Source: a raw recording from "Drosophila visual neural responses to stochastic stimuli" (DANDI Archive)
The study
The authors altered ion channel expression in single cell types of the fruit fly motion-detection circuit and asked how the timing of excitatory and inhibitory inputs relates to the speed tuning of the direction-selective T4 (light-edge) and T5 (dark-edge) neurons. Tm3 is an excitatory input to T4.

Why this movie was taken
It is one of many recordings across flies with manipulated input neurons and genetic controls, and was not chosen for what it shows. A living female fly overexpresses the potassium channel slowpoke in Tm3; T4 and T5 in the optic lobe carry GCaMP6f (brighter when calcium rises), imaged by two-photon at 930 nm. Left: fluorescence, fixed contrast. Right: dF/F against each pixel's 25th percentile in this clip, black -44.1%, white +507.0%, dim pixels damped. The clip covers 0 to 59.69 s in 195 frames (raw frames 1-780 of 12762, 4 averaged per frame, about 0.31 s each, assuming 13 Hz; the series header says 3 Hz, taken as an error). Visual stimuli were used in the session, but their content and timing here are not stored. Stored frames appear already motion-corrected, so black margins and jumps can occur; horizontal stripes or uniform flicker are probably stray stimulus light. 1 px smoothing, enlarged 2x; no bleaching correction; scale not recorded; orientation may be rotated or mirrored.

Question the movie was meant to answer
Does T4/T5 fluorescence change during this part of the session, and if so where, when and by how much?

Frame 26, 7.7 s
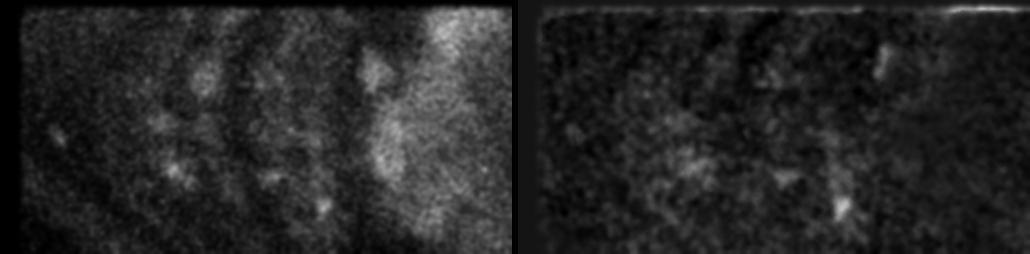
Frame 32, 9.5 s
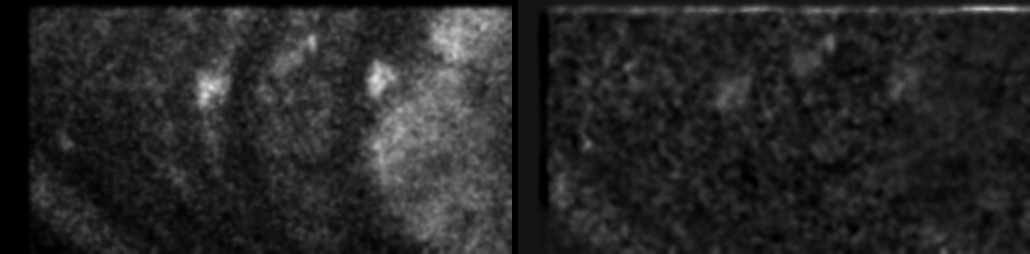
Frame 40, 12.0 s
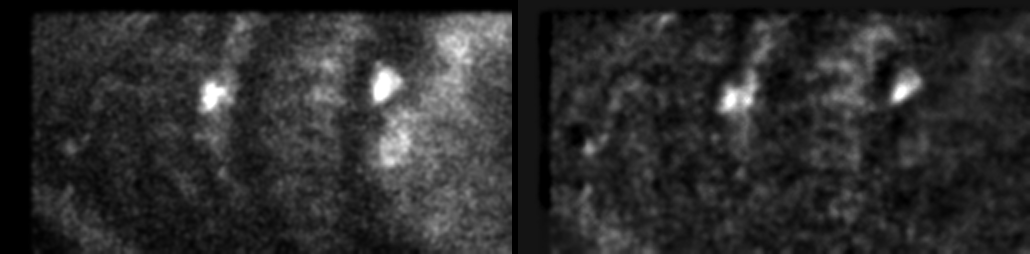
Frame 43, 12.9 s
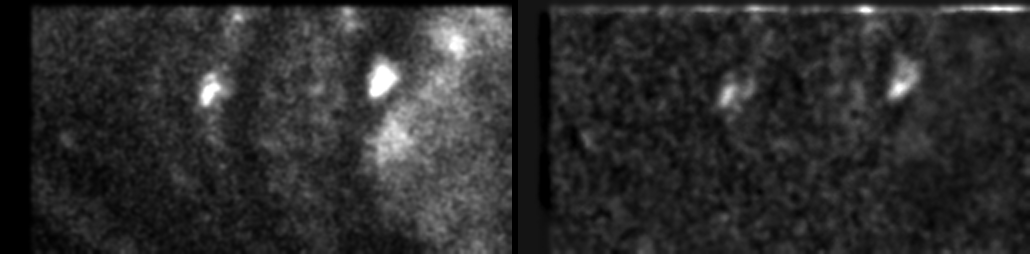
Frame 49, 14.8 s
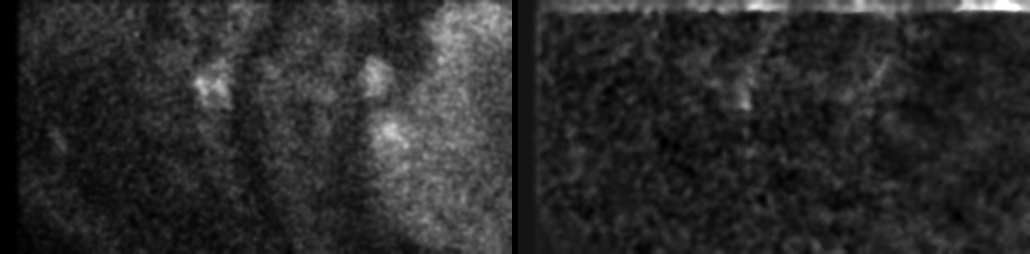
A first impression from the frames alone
Activity travels up the bands in two bright-onset episodes and down them in the one between. Seen: activity moves up at 7.4-8.6 s (both bands) and 55.4-57.5 s (mainly the inner band), and down at 32.6-33.8 s in both bands. All three accompany a background rise. Known: T4/T5 are retinotopic, so a moving edge should recruit columns in order. Inference: the same tissue is crossed in opposite directions at the same phase of the light cycle, which suggests that the stimulus direction changed between presentations. Internal spread of activity is a less likely alternative. If the edge speed were recovered, the travel would give column-by-column timing even without a stored stimulus.

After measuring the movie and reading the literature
Calcium waves follow the moving visual stimulus
Activity in fly motion-detecting cells sweeps along their bands in opposite directions at two shared times in four of five other flies, as expected if an edge crossed the screen one way and then the other, but the three sweeps first picked out in this fly do not themselves show that reversal.

T4 and T5 form a map of visual space, so an edge crossing the screen should light their columns in order. The first reader saw up, down and up at three brightenings and inferred a change of stimulus direction.

What went against that comes first. In this fly, tissue active in two of the episodes keeps positively correlated latencies (+0.82, +0.50, +0.62), so the reversal of the same tissue is not shown. Each brightening contains an early wave that runs upward 3 times of 3 (row-level rho -0.88, -0.77, -0.86). The downward sweep at 32.5-34.4 s is real in the upper bands (B2 +1.00), but is a separate, later wave and weakens at the strictest threshold (+0.59, p 0.077). Its counterpart near 12 s has no clear direction here.

The inference nevertheless holds in other animals. In 4 of 5 other movies, sweeps near 12 and 34 s run in opposite directions (|row rho| 0.95 or more at threshold 5). In the 3 flies where the same blocks can be compared, order reverses: -0.80 (n=112), -0.80 (n=73), -0.91 (n=48). One is an unmanipulated Mi1 control, so slowpoke overexpression is not required. In a fourth fly only 5 blocks are shared, and the fifth shows no wave. The second pair, near 24 and 46 s, is weaker: opposite in 3 of 5, with shared-block reversal in 1 of 2 (824 -0.86; 828 +0.20).

What is seen is ordered activity that reverses at common times. That an edge on the screen caused it is inferred: no stimulus log or scale is stored. In unresponsive fly 390, stray light has a roughly 24 s cycle and time-mirrored ramps, but mirroring held for the rise in only 3 of 4 other flies and for the fall in none. Tissue motion and internal waves are unlikely, because displacement is small beside the sweeps and the timing is shared. Averaging to 0.31 s limits speed estimates, especially near 8 s, but would not create opposite directions at shared times. The excerpt ends before the third late wave is complete.

The early wave appears at all three brightenings in only 2 of 6 flies, and its cause is untested; a second stimulus component is the simplest account.

The source article could not be opened, so its Methods may already explain everything here. The nearest paper opened, PMC8769539, used ON and OFF edges and describes T4/T5 as retinotopic. Ordered, direction-dependent recruitment is therefore expected physiology, helpful for recovering the stimulus sequence but not a discovery.

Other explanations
Tissue motion: about 2%. Sweeps were measured after registration; residual shifts are 1.2-3.3 px in the four y-axis flies, but up to 7.8 px in control 315, whose sweep is over 100 px along x.

Stray light alone: about 3%. Sweeps are local and survive subtraction of the frame median, though not every spatial pattern of stray light is excluded.

Internally generated waves: about 3%. Four flies share times and directions near 12 and 34 s.

Different bands answering different directions, with no reversal in shared tissue: true for the main movie's evidence; in 824, 828 and 315 shared blocks do reverse at 12 versus 34 s.

EARLY wave, untested cause: another stimulus component or visual-field region (about 60%), or a brightening response with a latency gradient (about 30%).

Slowpoke as cause of the reversal: disfavoured, since 1 Mi1 control and 1 RNAi fly also reverse; no group comparison is possible from these counts.

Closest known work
Nearest: PMC8769539 (opened, passages read). Same: GCaMP6f in T4/T5 axon terminals, ON and OFF edges in several directions, retinotopic organisation. Differs: tuning maps, not latency sweeps, in the passages read; no channel manipulation. Left as new: nothing of principle, only these flies' sweep timing and, unexplained, the early wave.

PMC5582866 (opened, passages read): columnar, retinotopic neuropils; strong direction selectivity per layer for gratings and ON/OFF edges.

PMC5047565 (opened, passages read): T4/T5 terminals as a topographic map for grating directions; static maps.

PMC6797552 (opened, passages read): antero-posterior axis inverts from medulla to lobula but not to lobula plate. It would matter only if the bands are different neuropils, which was not established.

PMC7069908 (opened, passages read): review of T4/T5 subtypes.

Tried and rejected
Could averaging or excerpting produce it? Four raw frames are averaged per frame (0.31 s), so slopes of 8-10 ms/px over about 80 px rest on 2-3 frames and their apparent speed may be distorted; averaging cannot make opposite signs at two shared times. The clip stops at 59.7 s, so the late wave after the third brightening is cut off and only one full reversal (two directions, each with two sweeps) was sampled per fly. Each image is one plane, so movement of activity through depth is invisible. Contrast was set per movie and 8-bit frames were converted back approximately; saturation could blur the peak of the brightest patch.

Other cautions: the split at 32.65 s was chosen after seeing the kymographs and shortens the second early wave. Block p-values ignore spatial correlation; row-level tests reduce but do not remove this. The shift null printed no result for 315 or 390. The mirrored-light test failed for the fall in all four responsive flies tested. Lag maps at raw rate and comparison with the stimulus log, both requested by the first reader, could not be run.

